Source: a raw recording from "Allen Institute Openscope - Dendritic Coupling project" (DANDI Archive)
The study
The project uses two-photon calcium imaging of visual cortex in awake, head-fixed mice, free to run on a wheel, to ask how activity in distal apical dendrites relates to activity in cell bodies when visual input matches or violates learned patterns.

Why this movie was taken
It is one of many sessions, not chosen for what it shows. Female mouse 647715 (Rbp4-Cre;Camk2a-tTA;Ai93, 156 days old), anteromedial visual area; GCaMP6f in layer 5 pyramidal neurons, brighter when calcium rises with activity. Two planes recorded simultaneously at 9.5 Hz: left, nominal depth 10 µm, aimed at apical dendrites; right, 344 µm, aimed at cell bodies. Contrast is fixed but set separately per panel (gamma 0.7); a bright cell can ghost at the same spot in the other panel. Motion-corrected and denoised by the authors; 3 raw frames averaged per frame (about 0.3 s); 160 frames, 0 to 50.11 s, a short excerpt. Scale not recorded. Movies, with 1 s blanks between: 'flower' reversed 0.7-9.7 s; 'flower' forward then reversed 10.7-19.7 s; 'Touch of Evil' reversed then forward 20.7-29.8 s; 'worms' reversed 30.8-39.8 s; 'Touch of Evil' forward then reversed 40.8-49.8 s. Running speed reads 0 cm/s throughout.

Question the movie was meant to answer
Does fluorescence change in either plane during forward or reversed movies or blanks, where and when, and do the two planes change together?

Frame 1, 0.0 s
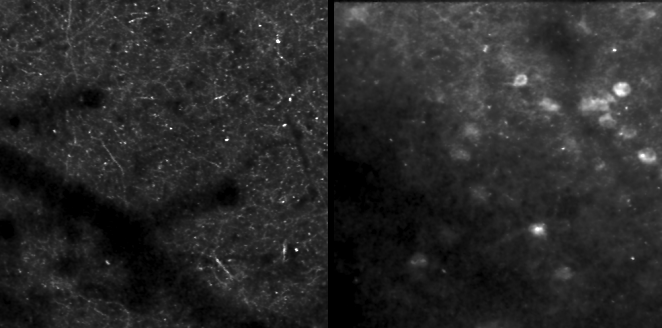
Layer 5 pyramidal neurons in this higher visual area span the cortical depth. Each soma integrates synaptic input and fires the output spikes, while its apical dendrite climbs to a tuft near the pia that, in other work, receives much feedback from other cortical areas and higher-order thalamus. Spikes and dendritic electrical events can open voltage-gated calcium channels, and NMDA receptors also admit calcium; GCaMP6f reports the rise within a fraction of a second and dims over several tenths. The experiment asks whether tuft and soma signal together when familiar or time-reversed movies play, though matching a given tuft branch to its soma is not possible from this view.

The animal is now stationary in the blank before the first reversed movie. The superficial plane holds thin dendritic lengths and many bright puncta, probably processes cut in cross-section, spines or some axons, interrupted by unlabelled blood vessels. In the deep plane roughly a dozen or more somata stand out, some as rings because GCaMP is largely excluded from the nucleus. The dim region holding only faint somata may lie under vessels that block light, or express less indicator. One frame cannot separate active cells from strongly expressing ones, so this is the baseline.

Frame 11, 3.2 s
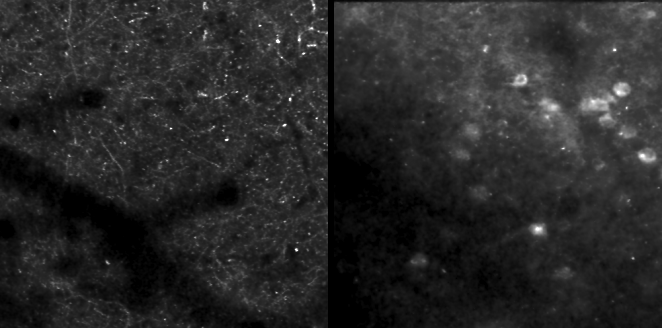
One layer 5 pyramidal neuron probably fires a brief burst of spikes. In the dim part of the deep plane, its GCaMP6f signal is already up at 0.6 s, peaks near 0.9 to 1.3 s, then decays through 2.2 s to about baseline by 3.2 s. This fast rise and slower fall fits calcium entry followed by clearance and indicator unbinding. Because the rise starts at or just before movie onset, it cannot be credited to the movie. Most other somata hold steady, so their brightness need not mean ongoing firing.

The tufts signal in separate, brief episodes. Short segments and puncta light up at 0.9 s, in step with the somatic burst; a few processes beside the large vessel follow at 1.6 s, an oblique process and a neighbouring segment at 2.2 s, and several segments far across the plane at 3.2 s, perhaps branches of one tuft. The 0.9 s overlap could be one neuron or chance. Diffuse fluorescence also rises near the deep somata at 3.2 s, possibly an out-of-focus cell or neuropil, but this coincidence does not establish coupling. The first frame was not a fully quiet baseline: two superficial processes and one cluster soma lit then had dimmed by 0.6 s.

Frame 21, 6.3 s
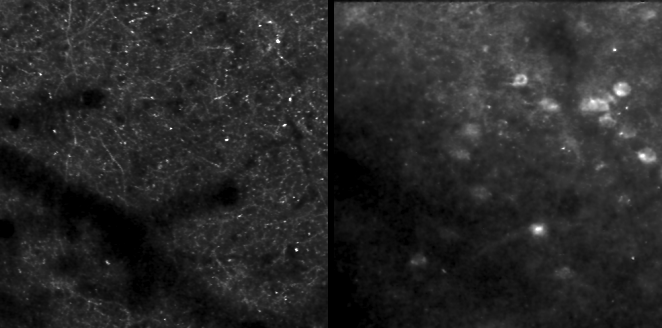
The tuft event seen at 3.2 s was brief: the far segments have lost most of their GCaMP6f signal by 3.8 s, while a beaded process nearby is bright from 3.5 s and then weakens. Calcium therefore rose and cleared in a restricted set of branches and did not spread through the superficial plane. A short dendritic spike, or spikes backpropagating into one tuft, would both fit; the beading could equally mean an axon.

In the deep plane, the diffuse glow among the somata also largely clears by about 3.8 s. A small punctate structure away from the cluster then flares briefly at 4.7 to 5.0 s, probably a neurite in cross-section. A second haze appears beside the soma cluster at 5.4 to 5.7 s and has mostly gone by 6.0 s, probably an out-of-focus neuron or local neuropil. One cluster neuron climbs slowly and modestly over the same second and stays raised at 6.3 s, perhaps a few scattered spikes. The tufts show no comparably strong event then; only a few superficial puncta brighten at 6.3 s. This weakens the case that the 3.2 s coincidence reflected coupling. The other sharp somata hold steady, so reversed 'flower' evokes no obvious population response.

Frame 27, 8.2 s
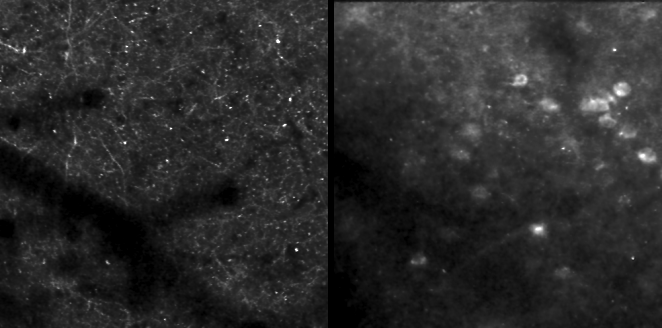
A single layer 5 neuron in the dim part of the deep plane probably fires a short burst: its soma starts to brighten at 6.6 s, peaks at 6.9 s and fades to near baseline by 8.2 s. The signal stays patchy around a darker centre, as expected for cytoplasmic GCaMP6f. It is the soma that burst at 0.9 s, now reaching about half that size. With its neighbours almost steady, this is sparse firing late in reversed 'flower'; one trial cannot say whether a movie feature drove it.

No comparable tuft event accompanies that somatic peak. The superficial plane brightens more than a second later: a branch far from the soma cluster begins to rise at about 7.9 s and is bright by 8.2 s, together with segments nearer the large vessel. Their near-synchrony suggests a shared tuft or common input, though continuity is not visible. At 8.2 s a faint, diffuse deep glow also spreads over about 5% of the plane, mostly on the same side of the field as those branches. The deep signal under the brightest segments is no higher than around them, so this is not a ghost; out-of-focus cells or neuropil joining a shared input is likelier.

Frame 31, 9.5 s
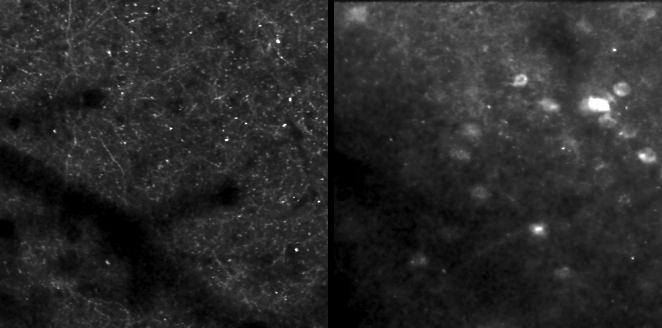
Activity spreads through both planes at once for about half a second, the broadest event so far. At 8.5 s a weak, diffuse GCaMP6f rise covers about 15% of the deep plane, mostly on the side away from the soma cluster; a second earlier it covered under 1%, and by 9.1 s it is nearly gone. Most sharp somata barely change and neither plane shifts, so calcium in neuropil or out-of-focus cells fits better than movement. Within it, a soma at the far edge of the plane is bright at 8.5 to 8.8 s and about half decayed by 9.1 s, as after a burst.

Above the same side of the field, the tuft event spreads: a branch beside the large vessel peaks at 8.5 s and a long oblique branch at 8.8 s, both largely dim by 9.1 s. Neither plane ghosts into the other at these spots. The oblique branch also lit at 2.2 s while the edge soma was quiet, so they need not belong to one neuron. A shared input reaching many layer 5 cells and tufts would explain the overlap best, though backpropagating spikes may contribute.

Then one neuron in the soma cluster rises abruptly to display saturation at 9.5 s, just before the movie ends, while its neighbours hold steady. No comparable branch lights up with it, so strong somatic activity need not bring a visible tuft signal; its tuft may lie outside the plane.

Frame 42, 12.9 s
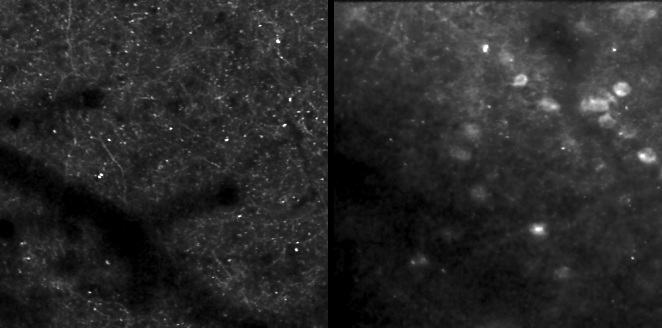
The burst in the soma cluster winds down in the blank: that neuron's GCaMP6f signal is still near saturation at 9.8 s, about half by 10.1 s and near baseline by 11.0 s, as expected once spiking stops and calcium is cleared. No population response follows the onset of forward 'flower' at 10.7 s. Instead, a soma beside the dark vessel region brightens from 11.3 s, peaks at 11.7 s and fades, so firing stays sparse while most neighbours hold steady.

Neurites in the deep plane now signal too. A thin process far from the cluster lights up at 12.0 to 12.3 s and is fading by 12.6 s, and a broad patch at the plane's edge brightens at 12.6 s. A compact, lobed structure much smaller than a soma, the one that flared near 5 s, flares strongly at 12.9 s with a faint thin process, perhaps a dendrite in cross-section. Neither has an obvious superficial counterpart that would suggest a ghost.

The superficial plane shows no extended branch event, but scattered puncta across one half of it brighten together at 11.0 s and again at 12.0 to 12.3 s. Their synchrony over a wide area suggests boutons of one axon, or one tuft cut at many points. A pair by the large vessel brightens at 12.6 to 12.9 s; that last coincidence cannot establish a shared neuron.

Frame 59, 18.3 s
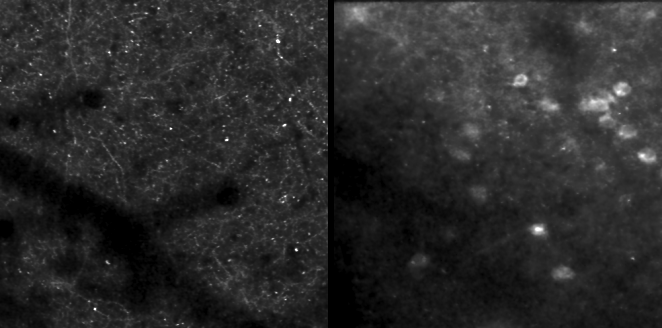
One neuron in the soma cluster fires another strong burst and then a second volley: its GCaMP6f signal saturates the display at 13.9 s, falls to about 60% by 14.5 s, climbs again to 15.1 s, then decays, with some signal left at 15.8 s and little by 16.4 s. It is the neuron that saturated at 9.5 s, now active for longer. Touching neighbours hold steady, and the superficial plane shows no comparable branch event at either peak. As at 9.5 s, a large somatic response occurs without a visible tuft partner, perhaps because its tuft lies elsewhere.

The small lobed structure falls by 13.9 s but flares again at 15.4 s with its thin process and a diffuse patch beside it, so it signals repeatedly. The puncta beside the large vessel do not return with it, weakening the idea of a shared neuron.

By 18.3 s, three well-separated somata brighten: one at the cluster's edge, one in the dim region, and the far-edge soma that burst at 8.5 s. Superficial segments also light up, including a curved process at 16.1 to 16.4 s, segments at 18.0 s and a puncta group at 18.3 s. This overlap could reflect shared input or chance. Firing remains sparse, with no population-wide response during this forward-then-reversed 'flower' movie.

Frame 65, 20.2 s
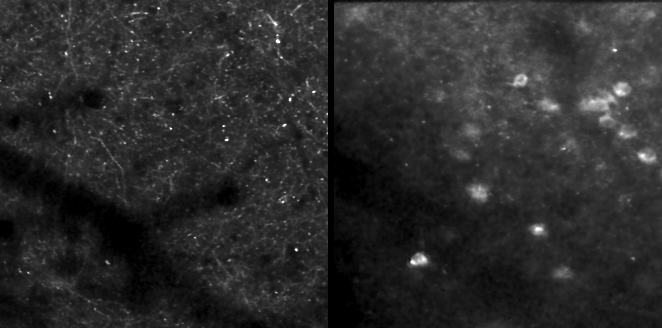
Layer 5 neurons fire in a loose sequence as 'flower' ends, still as sparse individuals. The dim-region soma already rising at 18.3 s peaks at 18.6 s. The neuron at the cluster's edge, also rising since 18.3 s, reaches display saturation at 18.9 s; nearly half its signal remains at 19.5 s and about an eighth at 20.5 s. A soma beside the dark vessel region brightens modestly at 18.6 to 18.9 s and is almost back by 19.5 s.

Two other dim-region somata follow, both clearly up by 19.9 s and bright at 20.2 s, in the blank. They rise too close to the 19.7 s movie end to call an offset response; shared input, an offset signal or spontaneous firing all remain possible.

Superficial segments and puncta far across the vessel begin to rise at 19.9 s, in the same frame as these somata, and are brightest at 20.2 s, so the order gives no direction. Several are the ones that lit at 0.9 s, and the more distant of the two somata also burst then. This repeated pairing makes a shared neuron or common input more credible, although that soma's smaller burst at 6.9 s had no such partner and the segments lie laterally far from it. Neither soma has a bright superficial counterpart, arguing against ghosts.

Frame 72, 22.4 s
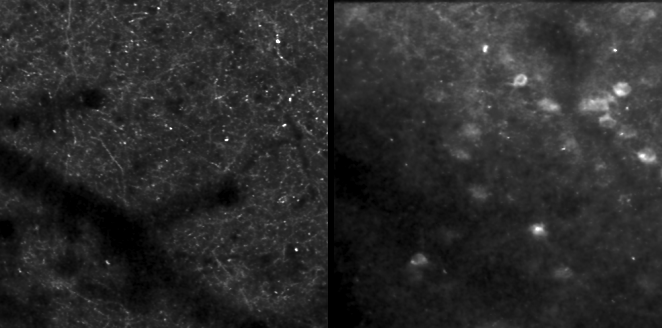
The dim-region neurons' bursts wind down at different rates as 'Touch of Evil' begins at 20.7 s. The soma nearer the cluster has lost most of its GCaMP6f signal by 20.8 s, whereas the more distant one dips at 20.8 s, climbs again to 21.4 s, then fades to a faint body by 22.4 s. That second rise suggests its spiking resumed into the movie. A diffuse glow appears beside it at 21.1 to 21.4 s, perhaps its own proximal dendrites or an out-of-focus neighbour. One cluster neuron also dims. A structure at the deep plane's edge brightens from 20.5 s, just before movie onset, and peaks at 20.8 s, but no population response follows the onset.

The superficial segments lit at 20.2 s have mostly dimmed by 20.5 to 20.8 s, well before the distant soma, so their calcium does not track its prolonged signal. Other brief events follow near the far superficial edge at 21.4 s, with an oblique process bright at 21.7 s.

At 22.4 s a compact deep structure, probably the same suspected dendrite as before, flares abruptly together with a thin process leading from it to the plane's edge, without a matching tuft event or superficial counterpart that would suggest a ghost.

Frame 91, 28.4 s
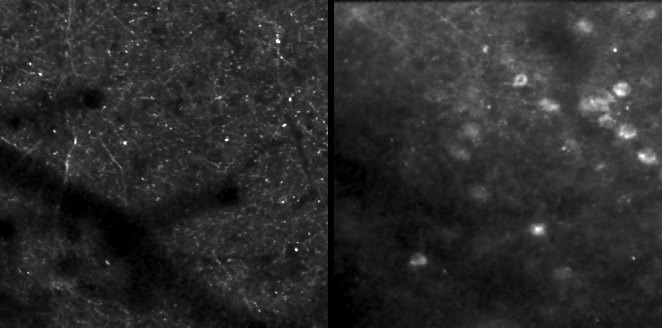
Layer 5 output stays low through the middle of 'Touch of Evil', then a few neurons fire again late in the movie. The suspected dendrite's flare is mostly over by 23.3 s, so its calcium rise was brief. Only small, short rises follow: a body beside the distant dim-region soma at 24.3 s and two structures at the plane's edges at 24.6 to 25.2 s. That distant soma probably bursts next: it peaks at 26.2 s, is dimmer at 27.4 s and partly raised again at 28.4 s. One cluster neuron rises modestly at 26.2 to 26.5 s as well. The wide set of superficial puncta that lit together at 11.0 and 12.3 s lights up again at 25.8 to 26.5 s, which strengthens the case for one axon or one tuft; no extended branch joins it.

By 28.4 s two separate somata have risen from faint bodies, one beside the dark vessel region from 28.0 s and one at the cluster's edge, while touching neighbours barely change. In that same frame, a superficial process lights up along several segments at the edge of the large vessel, as a dendritic branch would, and another short segment appears farther along that vessel. Neither risen soma has a bright superficial counterpart, so ghosting is unlikely. Backpropagating spikes or shared input could link the planes, but the branch lies laterally far from both somata, and chance remains plausible.

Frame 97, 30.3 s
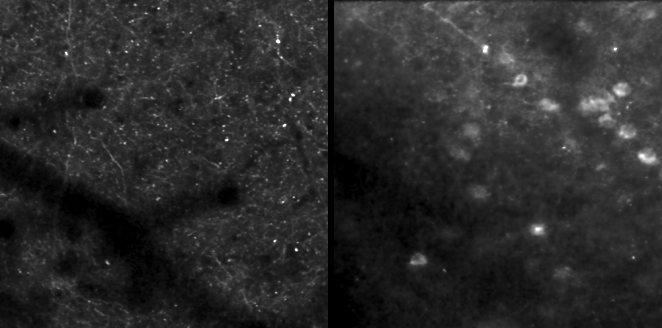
The superficial branch beside the large vessel and a layer 5 neuron at the cluster's edge rise together and then part. The branch and segments along the same vessel edge, dark until 28.0 s, peak at 28.7 s and are largely dim by 29.3 s. The soma starts in the same frame as the branch, at 28.4 s, holds at about half its final size through 28.7 s, and only then climbs to display saturation at 29.3 s, with about a quarter of its signal left at 30.3 s. Its first spikes could therefore have reached the branch, or a tuft event could have preceded the stronger burst; shared input also fits. But the branch stayed dark during this soma's 18.9 s burst, so the pairing is not consistent. Faint deep haze also spreads at 28.7 to 29.3 s, as in a weaker version of the 8.5 s event. The soma beside the dark vessel region fades, and touching neighbours hold steady.

At 30.3 s, in the blank, the suspected dendrite flares again together with the thin process running from it toward the edge of the deep plane. Their repeated joint rise suggests one neurite; an axon remains possible. A diffuse patch beside it also brightens. No bright superficial counterpart suggests a ghost, and no extended tuft event accompanies it: a short branched superficial process, lit from 29.6 to 29.9 s, is already dimming. One flare cannot establish an offset response.

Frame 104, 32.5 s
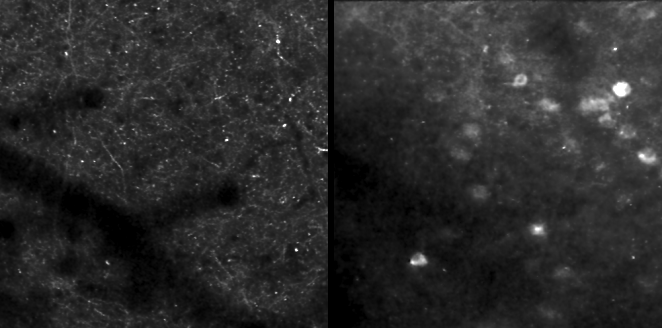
Layer 5 neurons continue to fire one after another as reversed 'worms' begins at 30.8 s, with no population response. The suspected dendrite and its process dip by about a third at 30.9 s, rise again together to a peak at 31.5 s, and are nearly gone by 32.5 s. Repeated joint flares strengthen the case for one neurite. The diffuse patch beside it follows the same course, so it may be an out-of-focus part of that neuron or a co-active neighbour.

Dim-region somata differ: one peaks at 31.5 to 31.8 s and then fades, while another is raised from 30.9 s and stays so, suggesting continued spiking. Meanwhile one cluster neuron fades.

Another cluster neuron probably bursts next, rising at 32.1 s and saturating the display by 32.5 s. Over the same frames, a short superficial branch lights up at the plane's edge, above the cluster's side of the field. In time and lateral position this is a close pairing, and it does not resemble a ghost. Yet the same segment brightened at about half this strength at 29.0 to 29.3 s while this neuron was quiet, so it does not simply follow that soma. Backpropagation or tuft-driven bursting would fit, but shared input or chance remains possible.

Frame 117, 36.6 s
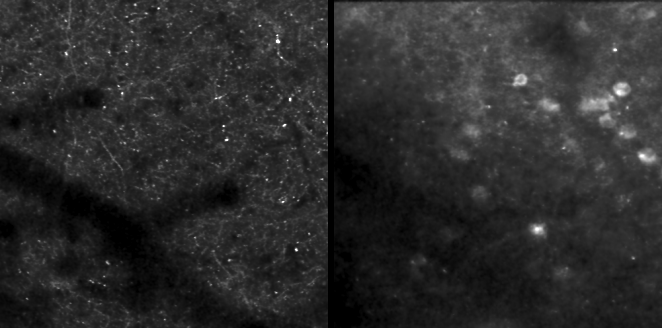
Layer 5 output winds down through the middle of reversed 'worms', with no strong new somatic burst. The cluster neuron that saturated at 32.5 s has lost about half its GCaMP6f signal by 33.1 s and nears its resting level by 34.4 s, its darker nucleus visible again. The short superficial branch paired with it falls faster, is nearly dark by 33.1 s, and then lights up again at 33.4 to 33.7 s while the soma only decays. That second flare has no somatic partner, so the branch probably belongs to another neuron or answers local input.

The dim-region soma farthest from the cluster fades more gradually, steeply to 33.7 s and then slowly to a faint body by 36.6 s, perhaps because a few late spikes followed its burst. A neuron at the cluster's edge steps up modestly at 35.3 to 35.6 s, to about a fifth of its 29.3 s burst, and stays there, as with sparse continuing spikes. The brighter dim-region soma nearer the cluster stays almost flat, so high resting fluorescence could explain it as well as continued spiking.

Near a faint deep soma, a few small puncta brighten around 34.7 to 35.3 s, then weaken, probably local neurites. Superficially, short segments light up at 35.3 to 35.6 s, and a puncta group that appears with them stays bright to the end of the interval, outlasting a single calcium transient.

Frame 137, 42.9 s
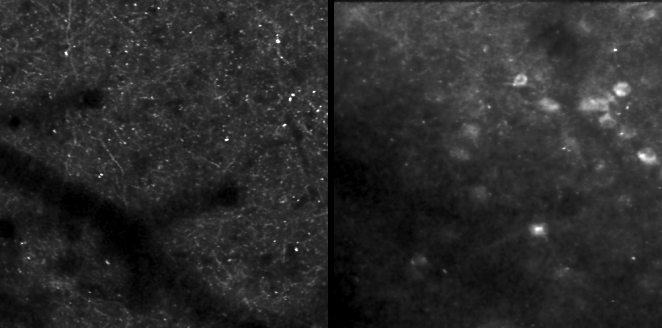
Layer 5 output stays low as reversed 'worms' ends, through the blank, and into the first 2 s of forward 'Touch of Evil', with a few single cells active. The cluster neuron at the plane's edge brightens at 38.4 to 38.8 s, is largely back by 39.7 s, and brightens again to the same level at 42.2 to 42.5 s, each perhaps a few spikes. A neighbour in the cluster that had stepped up near 35.6 s declines slowly until about 39 s, too slowly for one GCaMP6f decay, so its sparse firing probably tapers off.

Neither the movie's end at 39.8 s nor the onset at 40.8 s brings a population response. Just after onset, at 41.0 to 41.3 s, only that neighbour and a body beside the distant dim-region soma brighten briefly. The bright dim-region soma remains nearly flat through movie, blank and new movie, which favours a high resting signal over discrete bursts, although steady spiking could look the same.

Superficial puncta brighten in two separate places at 42.2 s, peak at 42.5 s and are fading by 42.9 s: a pair beside the large vessel and a group near the plane's edge. They start in the same frame as the edge neuron's second rise, so the planes do overlap here, but the same puncta were dark during its equal rise at 38.8 s. Shared input or chance fits better than one neuron. No extended branch accompanies them.

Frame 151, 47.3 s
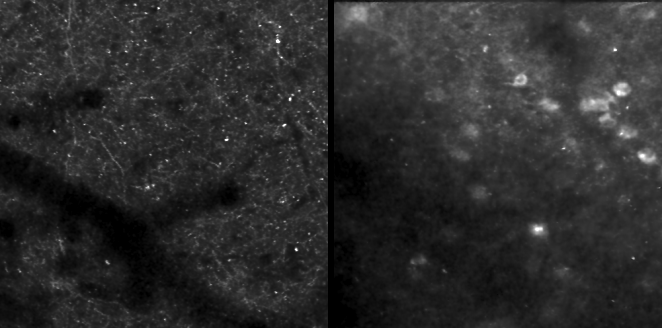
Layer 5 output stays sparse in the second half of 'Touch of Evil', but deep neurites signal again. The superficial puncta beside the large vessel dim by 43.5 s, so their calcium rise was brief. A thick, elongated process at the deep plane's edge, in the place that brightened at 20.8 s, then flares at 45.1 s and is mostly dim by 45.7 s, perhaps a dendrite or part of a soma cut by the edge. If the movie reverses midway, near 45.3 s, this flare is too early to be a response to the switch.

The compact structure, probably the suspected dendrite, begins to rise by 45.7 s, peaks at 46.0 to 46.3 s and has lost most of its signal by 47.0 s. Its thin process and the diffuse patch beside it brighten too, as before, favouring a shared neuron or co-active neighbours. A short superficial segment across the large vessel lights up at 46.6 s, after that peak; it lies laterally far away, so chance overlap is plausible.

At 47.3 s one cluster soma brightens modestly, and a haze appears at the far corner of the deep plane, over the soma that burst at 8.5 s, while most somata hold steady: no population-wide response to reversal.

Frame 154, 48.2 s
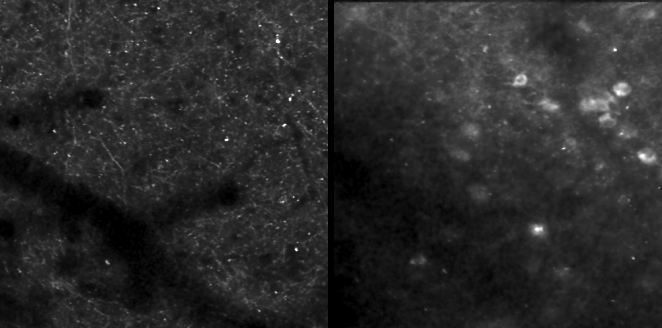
The few layer 5 elements that were active at 47.3 s fall back, and no neuron starts a clear new burst, so output is low again late in reversed 'Touch of Evil'. The modestly raised cluster soma loses much of its GCaMP6f signal by 47.6 s and is fainter still by 48.2 s. Its calcium rise was therefore small and brief, as after a few spikes. The haze at the deep plane's far corner also drops by 47.6 s and is nearly gone by 48.2 s, too fast for focus drift alone and probably calcium clearing from an out-of-focus cell or neuropil. The suspected trunk continues to dim slowly, while the bright dim-region soma stays flat.

In the superficial plane, a small group of puncta beside the large vessel, lit at 47.3 s, also dims over the first few tenths of a second. It lies laterally far from both fading deep signals, so their shared decay is weak evidence for coupling.

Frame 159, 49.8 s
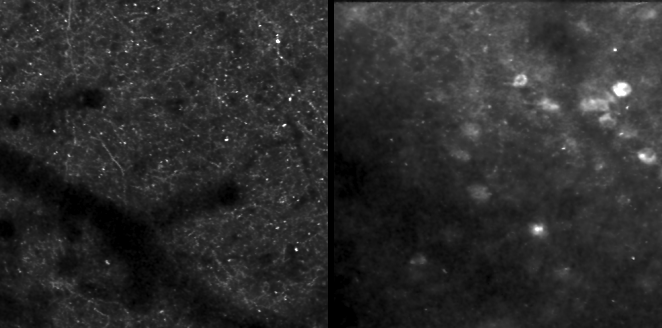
One layer 5 neuron in the soma cluster probably fires a burst as reversed 'Touch of Evil' ends. Its GCaMP6f signal is about half up at 49.5 s, then jumps to display saturation at 49.8 s, filling in the darker patches of the soma. This stepwise rise suggests a few spikes followed by a stronger volley. Because it starts before the 49.8 s movie end, it is not an offset response, and one trial cannot tie it to a movie feature. Touching neighbours hold steady, so the calcium rise belongs to that cell alone.

A dim-region soma also brightens slightly by 49.8 s, perhaps from a few spikes, while the suspected dendrite stays near its resting level.

The superficial plane shows no branch event during the somatic rise. This is the neuron that burst to a similar level at 32.5 s, and the edge segment that lit then stays dark now, which weakens that earlier pairing further. The absence of a visible partner does not rule out coupling, since the neuron's tuft may lie outside the plane.

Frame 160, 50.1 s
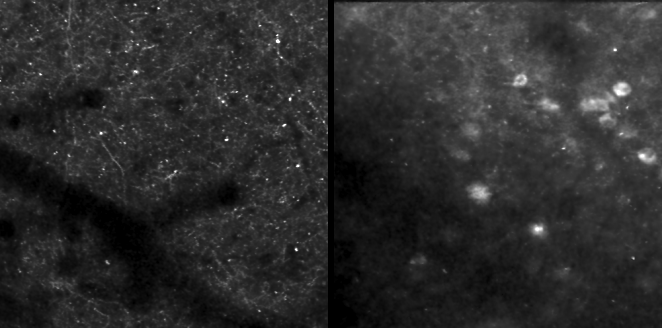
Output passes from one layer 5 neuron to another in the first moments after the movie ends. The cluster neuron's burst is already ending: its GCaMP6f signal falls from saturation and its darker nuclear region reappears, so calcium is being cleared faster than new spikes add it. A dim-region soma meanwhile rises sharply from a faint body, probably a burst. It is the cell that brightened slightly by 49.8 s, so its activity began around the movie's end, and an offset response is possible but unproven. Other somata hold steady.

A short superficial segment and adjoining puncta light up over the same interval, not far laterally from the rising soma. They are thin and displaced from it, so a ghost is unlikely. Backpropagating spikes or a local tuft event could link them, but this soma burst at 20.2 and 31.5 s without lighting that segment, and scattered puncta elsewhere brighten too, so shared input or chance is likelier. The excerpt ends before the decay, leaving sparse, individual firing, with both planes active but no consistent soma–tuft pairing.

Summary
Layer 5 pyramidal neurons fire output spikes from deep somata, while their apical tufts receive input near the pia. GCaMP6f reports calcium entering either compartment, so each flash probably marks spikes, a dendritic event or local synaptic activity. Here the neurons worked sparsely, usually one or a few at a time. Single somata rose within a few tenths of a second and faded over about one to two seconds (0.9, 6.9, 8.5-8.8, 11.7 s). Cluster neurons reached display saturation at 9.5, 13.9 (with a second volley at 15.1), 18.9, 29.3, 32.5 and 49.8 s while touching neighbours stayed steady. Others fired in loose sequence around 18-20 s, and a dim-region neuron brightened at 50.1 s. Output was low around 23-25 s and 34-43 s, with only modest single-cell rises. One event was broader: at 8.5 s a weak rise covered about 15% of the deep plane for about half a second, with tuft branches lit above the same side. Other branches or puncta lit briefly, notably at 3.2, 20.2, 28.4-28.7 and 50.1 s. A deep neurite flared repeatedly between 4.7 and 46.3 s.

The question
Partly. Fluorescence clearly changes in both planes, during forward and reversed movies and in blanks, mostly in individual cells and processes. No onset, offset or expected reversal brought a population-wide response, and one presentation per movie sequence cannot establish stimulus selectivity. Taken as whole planes, they do tend to change together: the extent of superficial and deep activity rises and falls in step (rank correlation about 0.5, above every time-shifted comparison), with no ghosting at bright spots tested. The link is hardly stronger for tissue in the same lateral place, so shared input or brain state may explain it. Single pairings are inconsistent: bursts at 9.5, 13.9 and 49.8 s lack a visible branch, the vessel branch rose with a cluster soma at 28.4 s but not at 18.9 s, and the edge segment lit with a soma at 32.5 s but without it at 33.4 s. Some segments lit at both 0.9 and 20.2 s with one dim-region soma, the best repeat. In V1 layer 5 neurons, nearly all tuft events also appear at the soma while about 40% of somatic events fade before the tuft (PMC6974354), so missing partners are not evidence against coupling. Without traced soma-tuft pairs, coupling within a neuron remains unanswered.

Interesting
1. The suspected trunk flares repeatedly, joined by a thin process (22.4, 30.3, 31.5, 46.0 s) and a diffuse patch. One neurite is fairly likely. Because the process runs within the imaging plane, a basal or oblique dendrite or an axon is as likely as an apical trunk. A z-stack or sparse single-cell labelling, followed by imaging along its length, would test this.

2. One dim-region soma stays bright and nearly flat, with a bright centre (0.0, 28.4, 42.9 s). It is not simply unresponsive: apparently the same cell, matched by its neighbours, showed large, prolonged rises in this mouse five days earlier. High resting calcium, steady firing, indicator in the nucleus, or a plane grazing the cell's end could explain this excerpt. Confidence is low. High-resolution imaging with a nuclear marker and a cell-attached recording would separate these.

3. Touching cluster neurons burst independently (9.5, 28.4, 49.8 s), suggesting different inputs or local inhibition despite their proximity. The independence is moderately secure here; its cause is a guess. Pairwise correlations over many repeats, then silencing of local interneurons, would test it.

